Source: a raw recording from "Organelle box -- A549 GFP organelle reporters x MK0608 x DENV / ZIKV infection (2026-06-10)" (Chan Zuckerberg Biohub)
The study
Live A549 human lung adenocarcinoma cells, each well carrying one GFP organelle marker and one mCherry virus reporter, are imaged in 3D with or without dengue or Zika virus, and with MK-0608 (an inhibitor of viral genome replication) or its solvent DMSO.

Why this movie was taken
It is one of 16 fields of well D6 (Zika virus plus 30 µM MK-0608), part of a collection comparing infection and drug arms; it was not chosen for what it shows. Top left: GFP-G3BP1, a stress granule marker. Top right: label-free phase, one plane. Bottom left: mCherry pAL17, a ZIKV translocation sensor; from general knowledge, such sensors are anchored in the endoplasmic reticulum and move into the nucleus once the viral protease cuts them. Bottom right: merge, GFP green, mCherry magenta. Four frames at 0, 6, 12 and 18 h after the first; filming began a few hours after virus addition, dose not given. 0.352 µm per pixel. GFP is a maximum projection that may not span the whole cell depth; gamma 0.7, bright parts can saturate; no bleaching, drift or focus correction. Cells can move, divide or detach unseen between frames.

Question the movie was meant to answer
With MK-0608 present, do the distributions of G3BP1 and of the sensor change over 18 h in cells exposed to Zika virus, and in which cells?

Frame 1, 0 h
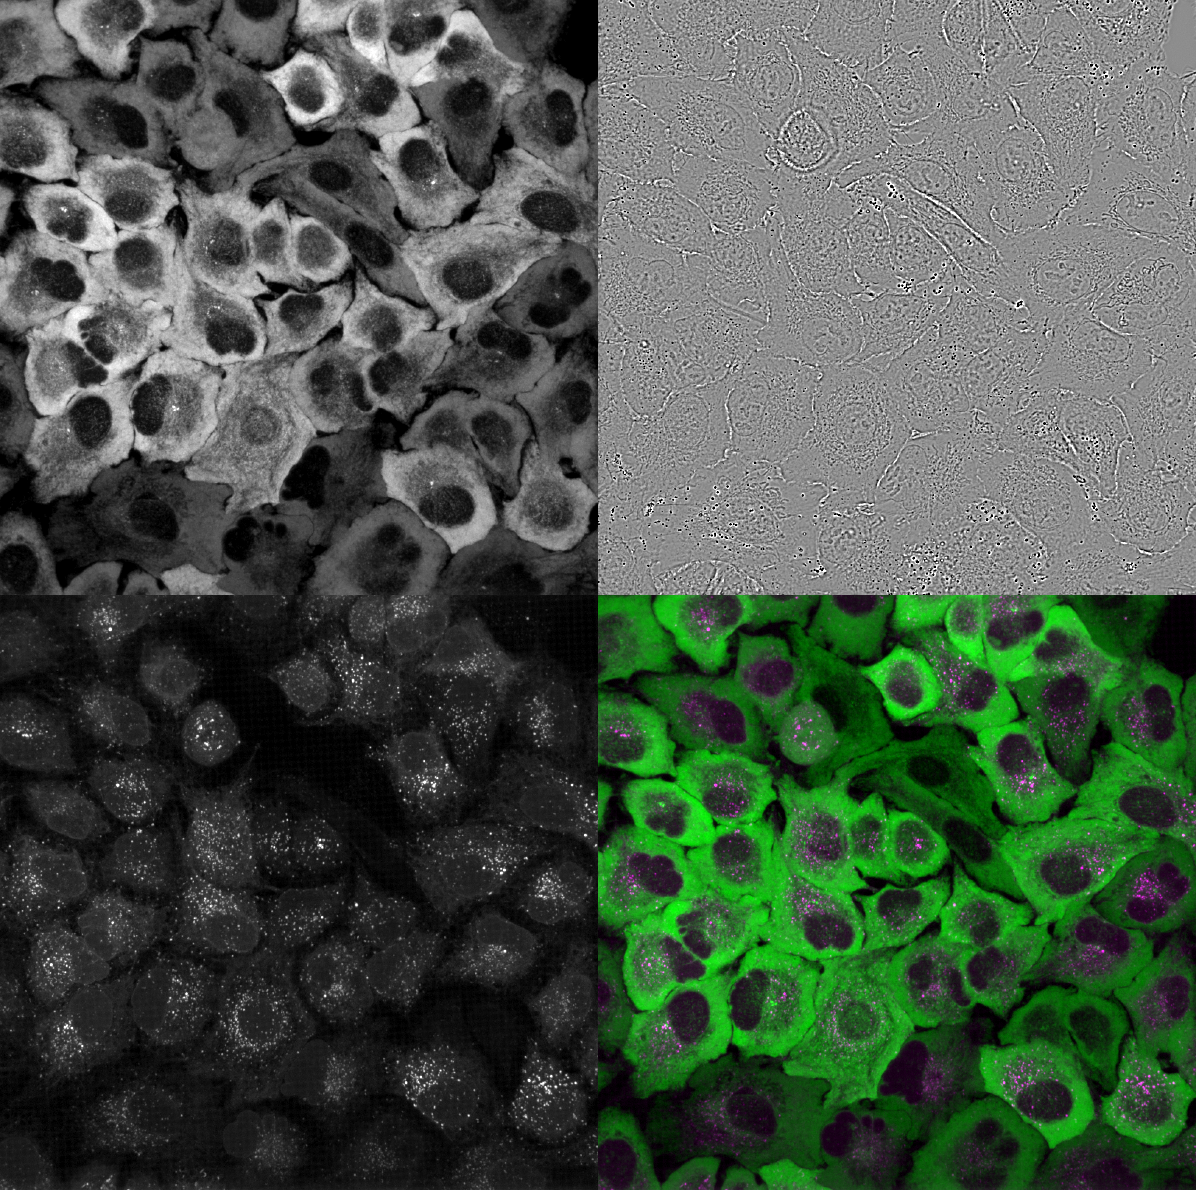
These A549 cells carry two reporters that probe different steps of Zika infection. G3BP1 is an RNA-binding protein that normally stays dispersed in the cytosol. When translation stalls, it condenses with untranslated mRNA into stress granules, although in other work Zika often blunts this response. The pAL17 sensor should stay on ER membranes until the viral NS2B-NS3 protease frees it to enter the nucleus. MK-0608, a nucleoside analogue, should stop the viral polymerase, so incoming genomes could still be translated but not amplified, probably leaving too little protease to move much sensor.

At this first time point the monolayer looks largely unstressed. G3BP1 fills the cytoplasm and is excluded from nuclei, at levels that differ several-fold between neighbours; a few cells hold small juxtanuclear specks, too sparse to call a stress-granule response. The sensor forms a dim haze with perinuclear puncta, perhaps mCherry accumulating in lysosomes. Several nuclei show faint sensor signal, possibly baseline leakage or out-of-focus cytoplasm, but none is strongly filled. Some cells, including the elongated pair near the centre, carry almost no sensor and cannot report protease. One rounded cell has G3BP1 throughout with no nuclear exclusion, so it is probably in mitosis, though it could be detaching. Which cells took up virus cannot be told.

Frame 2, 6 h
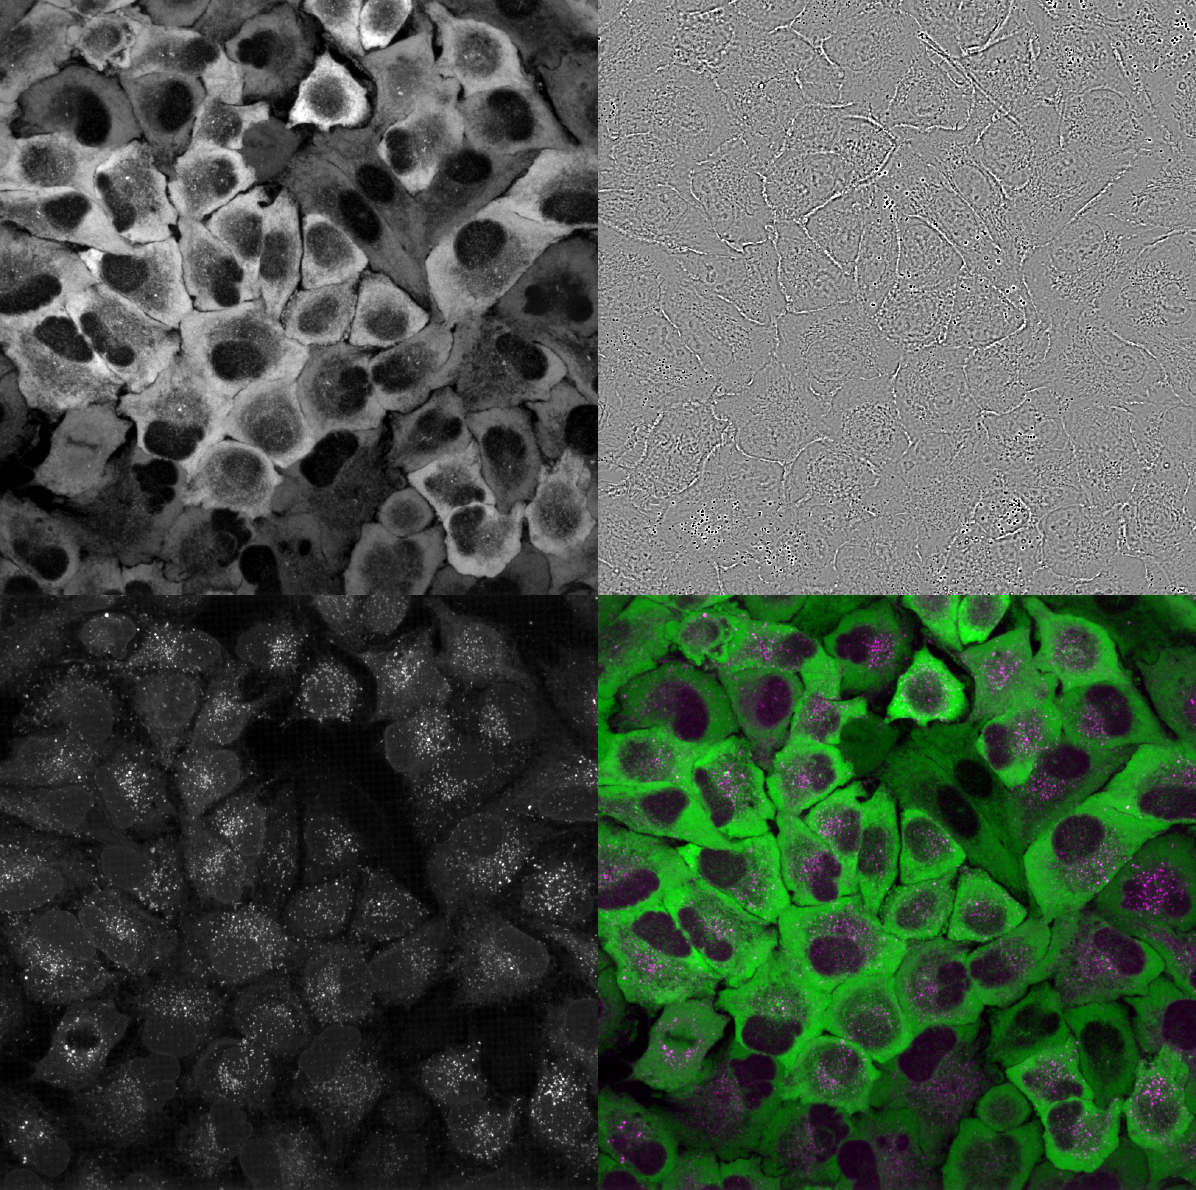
Six hours on, the monolayer shows neither a stress-granule response nor a clear sign of viral protease activity. G3BP1 stays dispersed in the cytoplasm and out of interphase nuclei, with only the same kind of sparse specks. The sensor remains in perinuclear puncta and haze: only about one nucleus in ten is clearly above its surrounding cytoplasm, about as at 0 h and as in uninfected wells. The faint nuclear signal is therefore probably baseline. This fits MK-0608 holding back replication. Too little time alone is a weaker explanation, because in a vehicle-treated infected field over 40% of nuclei already pass that level at 6 h, although those are different wells.

The cells are still moving and cycling. Near the lower left, one is in metaphase: G3BP1 is excluded from the narrow bar of chromosomes, while the sensor is kept out of the wider spindle region and its puncta ring it, as expected if most sensor still sits on membranes. A dim, sensor-poor cell beside the elongated pair has also lost nuclear exclusion and holds a faint bar-like shadow, so it is probably in mitosis too. The cell rounded at 0 h is no longer recognisable; division or detachment could explain that. At the upper left, one cell has a ragged, blebbed margin, perhaps early injury or respreading.

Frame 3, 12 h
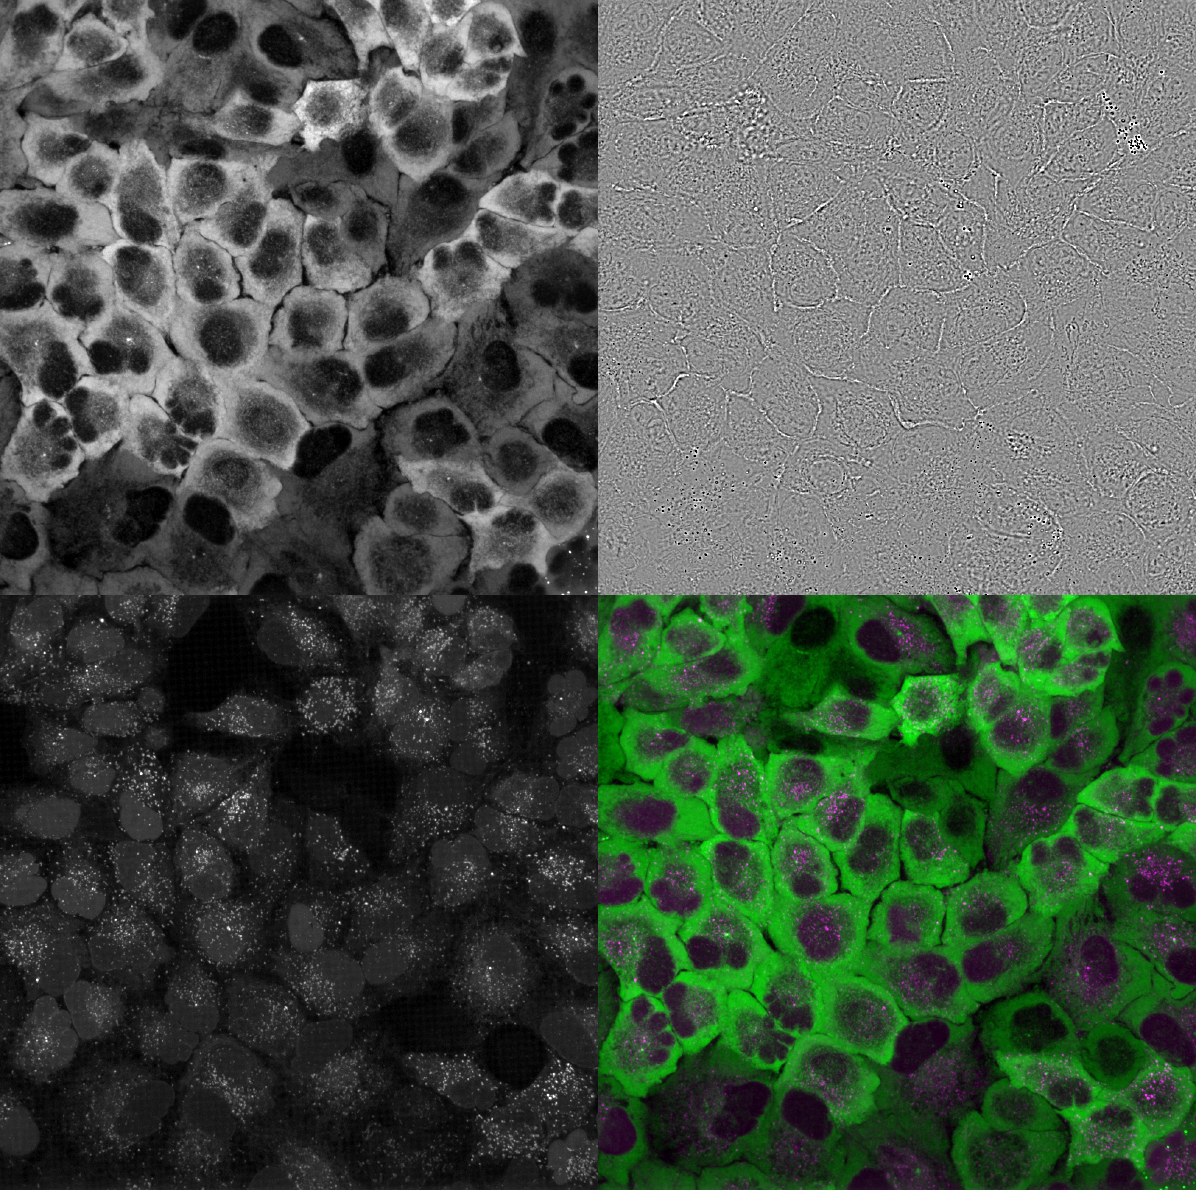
The sensor is beginning to shift toward nuclei. Roughly a fifth to a quarter of sensor-bearing nuclei now stand clearly above their surrounding cytoplasm, up from about a tenth, most often in the upper left, while perinuclear puncta persist and sensor-poor cells stay dark. Uninfected wells, with or without MK-0608, show no such rise by this time, so slow build-up of free mCherry is unlikely and viral protease is the best explanation. The shift is still weaker than in a vehicle-treated infected field, where over half of nuclei have passed that level, which fits a drug that delays infection without preventing all protease production.

The first clear stress granules also appear. At the lower-right edge of the field, one cell holds scattered bright G3BP1 granules in an otherwise dim cytosol, as recruitment predicts, and its lobed nucleus is filled with sensor above the surrounding haze. Elsewhere G3BP1 stays dispersed, apart from small specks beside some nuclei.

Deeply lobed nuclei are conspicuous at the lower left and upper right, but they were present at 0 h and are common in uninfected wells, so this is mainly a trait of the cell line, perhaps from faulty chromosome segregation, rather than a sign of infection.

The metaphase cell is gone, its outcome unseen. Near the elongated pair's former position, the sensor-poor cells now all have G3BP1-free nuclei, compatible with mitotic exit. The cell probably matching the blebbed one now has a smooth margin, favouring respreading.

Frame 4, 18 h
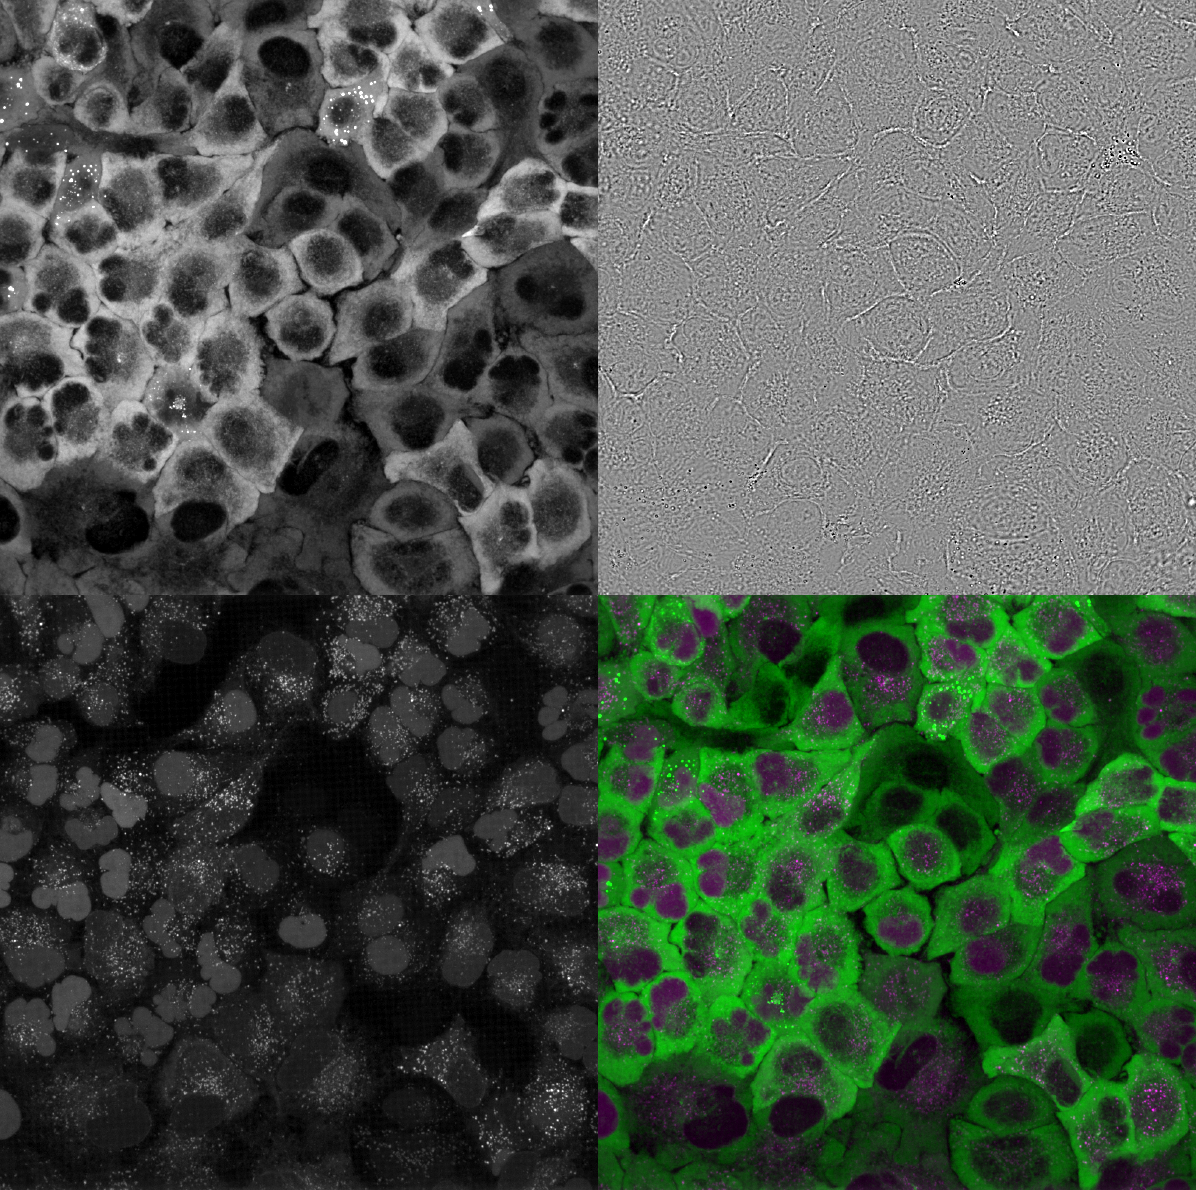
Infection is advancing across much of the monolayer despite MK-0608, and both reporters show it. More than half of sensor-bearing nuclei now stand clearly above their surrounding cytoplasm, most strongly in the left half and upper region. Median nuclear signal is about 1.4 times that at 12 h while the haze beside nuclei falls, so the sensor is moving between compartments rather than simply building up. Uninfected wells, with or without the drug, stay at baseline through 18 h, which strongly favours viral protease cleavage. A vehicle-treated infected field had reached this level by about 12 h, so the drug probably delays the response rather than abolishing it.

Many sensor-filled nuclei are lobed or kidney-shaped around a G3BP1-containing juxtanuclear zone. Uninfected cells have the same shapes and zone, so indentation by viral membranes need not be invoked, though infection might exaggerate it. The central sensor-poor cells keep smooth, oval nuclei.

G3BP1 has condensed into bright granules in a handful more cells, mainly upper left and upper centre, with another at the lower left; in one at the left, the cytosol between granules looks depleted, as recruitment predicts. Where a granule-bearing cell's nucleus can be seen, it holds more sensor than the nearby cytosol, so granules seem to arise within infected cells. Double-stranded viral RNA activating PKR could drive this; in other work Zika triggers PKR-dependent eIF2α phosphorylation (PMC10653888). Most cells with nuclear sensor still lack granules, so Zika may be suppressing them in most cells.

Cells are still cycling: below the centre, one has lost nuclear exclusion of G3BP1, spreads its sensor through the cell and shows a faint chromosome-like shadow, so it is probably in mitosis.

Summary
The cells report two steps of Zika infection: viral protease should release the ER-anchored sensor into the nucleus, and stalled translation should gather G3BP1 into stress granules. MK-0608 should limit both by blocking genome amplification. At 0 and 6 h, G3BP1 was dispersed in the cytoplasm and the sensor lay in perinuclear haze and puncta, with faint signal in a few nuclei, as in uninfected wells. The cells stayed motile and cycling, with one in metaphase at 6 h. By 12 h, roughly a fifth to a quarter of sensor-bearing nuclei stood clearly above their cytoplasm, and one cell at the field's edge had G3BP1 granules. By 18 h, more than half of nuclei did, while the haze beside them dimmed, and a handful of cells had bright granules. Both responses were thus first clear at 12 h, although six-hour sampling hides their order within each cell. Viral protease made despite the drug is the likeliest cause of the sensor shift. The monolayer also became more crowded, and I saw no widespread cell loss.

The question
Largely answered. Both distributions change. The sensor moves toward nuclei weakly at 12 h and clearly at 18 h, mostly in the left half and upper region; many lower-right cells keep mainly puncta, and the sensor-poor central cells cannot report. G3BP1 forms granules in one cell at the lower-right edge at 12 h and in a few cells at the upper left, left, lower left and upper centre at 18 h; most cells with nuclear sensor keep it dispersed. Uninfected fields, with or without MK-0608, showed neither change, so both depend on virus exposure rather than on the drug or imaging alone. In a vehicle-treated infected field, over 40% of nuclei were already sensor-rich at 6 h and granule-bearing cells were far more numerous by 12 h. MK-0608 therefore probably delays the sensor shift by roughly six hours and reduces granule formation. That comparison rests on few fields and one well per arm. An independent viral stain, replicate wells and closer time points are still needed.

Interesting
1. *Granules arise in only a minority of sensor-positive cells.* Granule-bearing cells whose nuclei could be seen here had sensor above the nearby cytosol, so granules probably mark a subset of infected cells, although the link looked less strict in the vehicle field. Zika may suppress granules in the rest; in other work it limits even arsenite-induced granules (PMC6613768). The granule-bearing cell at upper centre probably descends from, or is, the very bright G3BP1 cell seen there earlier, and excess G3BP1 can itself promote granules. Low confidence in cause. Stain dsRNA, phospho-eIF2α and endogenous TIA1, and repeat with a PKR inhibitor.

2. *Many nuclei are lobed around a G3BP1-containing zone.* Such nuclei were present at 0 h and are common in uninfected wells with and without drug, so pre-existing or division-related defects of this cell line are the main explanation. Viral membranes might exaggerate the lobing, but this movie does not show it. Stain NS3 or dsRNA, lamin and centrosomes, and score lobing against infection.

3. *Sensor relocation is regional.* Neighbouring cells may share early infection, local spread, ancestry or sensor level. The pattern is fairly clear, the cause a guess. Track lineages at shorter intervals, and block spread with neutralising antibody.

